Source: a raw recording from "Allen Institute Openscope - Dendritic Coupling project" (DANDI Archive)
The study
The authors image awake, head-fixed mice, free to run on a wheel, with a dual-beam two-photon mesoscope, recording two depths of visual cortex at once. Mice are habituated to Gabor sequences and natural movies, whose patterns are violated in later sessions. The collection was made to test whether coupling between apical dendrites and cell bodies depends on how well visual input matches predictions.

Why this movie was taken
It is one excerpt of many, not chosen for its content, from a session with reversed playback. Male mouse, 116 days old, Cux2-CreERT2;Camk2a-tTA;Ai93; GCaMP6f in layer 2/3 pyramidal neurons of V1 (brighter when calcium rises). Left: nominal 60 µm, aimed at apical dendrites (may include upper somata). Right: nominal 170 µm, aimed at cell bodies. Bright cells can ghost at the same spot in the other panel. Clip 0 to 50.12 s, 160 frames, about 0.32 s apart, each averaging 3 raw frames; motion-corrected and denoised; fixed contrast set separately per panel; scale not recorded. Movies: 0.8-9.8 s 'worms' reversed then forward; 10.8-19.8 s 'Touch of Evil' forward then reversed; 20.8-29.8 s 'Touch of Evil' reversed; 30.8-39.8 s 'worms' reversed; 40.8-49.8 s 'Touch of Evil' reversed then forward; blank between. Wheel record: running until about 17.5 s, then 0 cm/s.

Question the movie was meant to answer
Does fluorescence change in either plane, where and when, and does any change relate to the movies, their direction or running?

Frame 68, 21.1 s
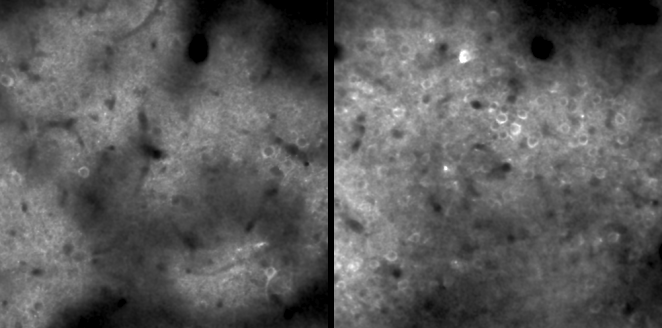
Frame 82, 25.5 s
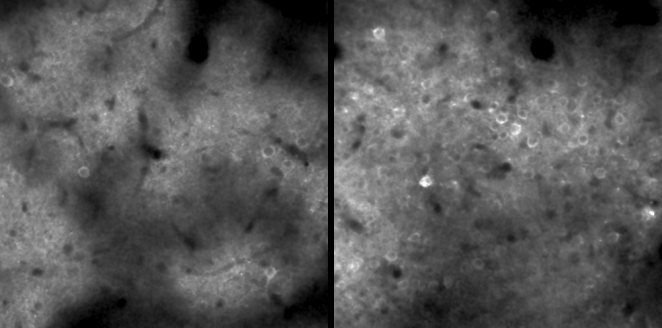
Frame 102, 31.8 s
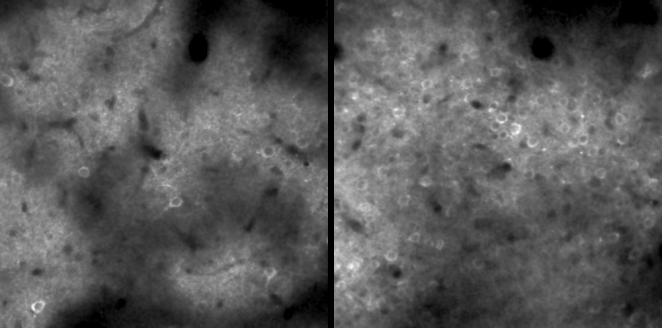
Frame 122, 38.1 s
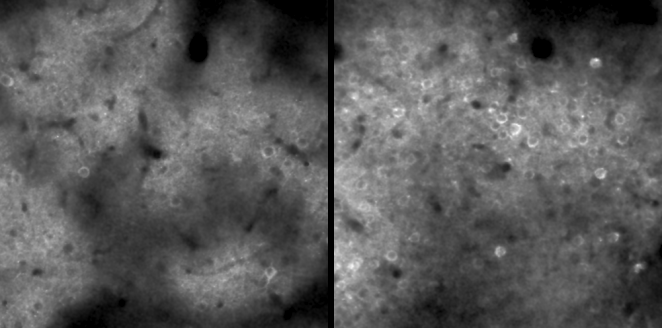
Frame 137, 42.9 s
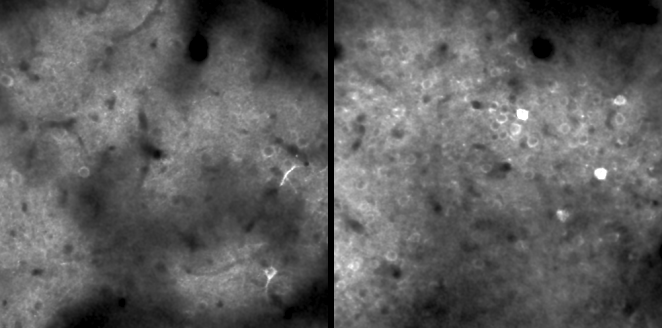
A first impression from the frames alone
An ordered sequence spanning both depths returns 20 s later under reversed 'Touch of Evil', with the mouse still. Seen: the beaded dendrite (21.4, 41.3-41.6 s), edge process (22.1, 41.9 s), cluster ring, short process and several deeper somata (22.7, 42.9 s), an upper soma (23.0, 43.2 s) and the edge pair with two deeper somata (24.0-24.3, 43.5-44.1 s) light at the same sites, in the same order, at nearly the same delays. The notes report a correlation of about 0.6 against at most 0.37 at other offsets. Established: V1 neurons can fire in sparse, reliable episodes to natural movies. Inference: film content probably sets the timing, and dendritic sites are timed as reliably as somata. A stereotyped internal sequence triggered by movie onset remains possible. Only two repeats are available.

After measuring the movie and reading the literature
Repeated film partly replays V1 firing times
When the same backwards film clip was shown again 20 seconds later, many of the same cells in mouse visual cortex, and a handful of thin processes above them, lit up at nearly the same delays, which is how visual cortex is already known to respond to repeated films.

Two tests that the interpretation needs are missing: the film started at shifted frames, which would separate frame-locking from a sequence triggered by this film's onset, and enough shallow sites to compare dendrites with somata. Within those limits, the repeat itself is real.

During two reversed showings of 'Touch of Evil', 20 s apart and with the mouse still, overlapping sets of sites brightened at matching delays. Population similarity peaks at the spacing of the onsets in both planes. With ROIs defined without the second showing and pieces of one cell merged, 17 deep units were active both times (5.4 expected), and 14 of 17 peaked within 0.4 s of their earlier delay. In the shallow plane 3 of 3 shared units did so, too few for significance (p=0.35). An earlier, more favourable shallow figure counted parts of one process separately. Motion, splicing and leakage between planes are excluded; denoising and averaging blur delays but cannot copy events over 20 s (inference).

It is a loose sequence: 22 of 39 deep units active in the first showing failed in the second, three of the 17 shifted by 0.8-3.1 s, and delay order correlated only 0.53.

What sets the timing? Reversed 'worms' starts a different pattern with the mouse equally still, and repeats its own. Forward 'Touch of Evil' starts another, though running differed then. Across five movies, all 5 of 5 pairs of same film and direction, all from one mouse, beat all 45 non-matching pairs in the shallow plane; in the deep plane only 1 of 5 did, and one non-matching pair reached 0.21. The forward start aligns best with a forward onset recorded 16 days earlier. A generic onset sequence is thus ruled out here, and film content is the likely driver. Against tidy specificity, reversed responses hardly match between days 116 and 120, timing on day 120 is weak (2 of 7 deep ROIs), and the two showings still agree at 6-7.5 s, when the second may already run forward.

The shallow signals may simply be somatic spikes invading the dendrite; their parent cells are unknown.

None of this is surprising. Xia and colleagues, using a clip from the same film in the same area and layer, showed sparse, precisely timed, stochastic episodes that keep their times but not their rates over weeks. I found no paper for this dataset. What is left as new is reversed playback and about three shallow processes. Pooling the session's trials, with switch times and processes traced to somata, would show whether the dendrites add anything.

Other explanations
1. One stereotyped sequence triggered by any movie onset: rejected in this clip, since different films and forward against reversed give different patterns. A sequence specific to film and direction but triggered by onset remains possible (about 6%); shifted starts would be needed.
2. Running or arousal: still in T2, T3 and W2, yet only T2 and T3 match; the worms repeat survives a change from running to still. About 2%. T1 against T2 is confounded, because the mouse ran until about 17.5 s. Film-locked eye movements cannot be tested; they would still be stimulus-driven.
3. Crosstalk: at most 12% of amplitude and at distinct sites; cannot make the repeat.
4. Processing: the authors' denoising and the averaging of 3 raw frames can smear events by fractions of a second (inference), which limits delays to about 0.3 s, but cannot copy them across 20 s; no shift or spliced frames. Excerpting one 50 s clip gives only two showings and could have picked a good pair; the other four matching pairs are weaker in both planes.
5. Slow drift of the active set: start-time nulls do not reach the observed value.

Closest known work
PMC8397750 (Xia et al. 2021; opened, passages read): awake mouse V1 layer 2/3, calcium imaging, a 30 s Touch of Evil clip, 30 trials a session. Neurons respond in sparse, precisely timed, stochastic episodes (median 0.66 s), stable in time but not in rate over weeks. Same: area, layer, film title, sparse timing, failures. Different: in the passages read there is no reversed playback and no second, dendritic plane.
PMC6974354 (Francioni et al. 2019; opened, passages read): layer 5 tuft and somatic signals in V1 are highly coupled regardless of visual stimulation or running. Different layer and stimuli (gratings, darkness).
PMC8397766 (Marks and Goard 2021; not opened, abstract): V1 responses to natural movies drift across sessions; in line with the weak day 116 to 120 match.
PMC7018721 (not opened, abstract): sparse, reliable V1 responses to natural images.
Left as new: reversed playback, and about three shallow processes recorded at the same time as the somata.

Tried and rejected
Mirror (time-reversed) alignment of forward T1 to T2: no match from the start of T1 (-0.10 to 0.04); late T1 values are inflated by slow signals in adjacent seconds and were not used. Direction switch: T2 and T3 still agree at 6-7.5 s (0.27 in both planes) although T3 should turn forward at an unrecorded time; this cannot be interpreted and may count against strict direction specificity. Flower in mouse 656228, forward against reversed start, also agrees at the same delay at 3-4.5 s (0.30, 0.27), perhaps slow signal from a neighbouring trial. Not possible: shifted film starts, pooling all session trials, gaze, tracing shallow processes to somata.

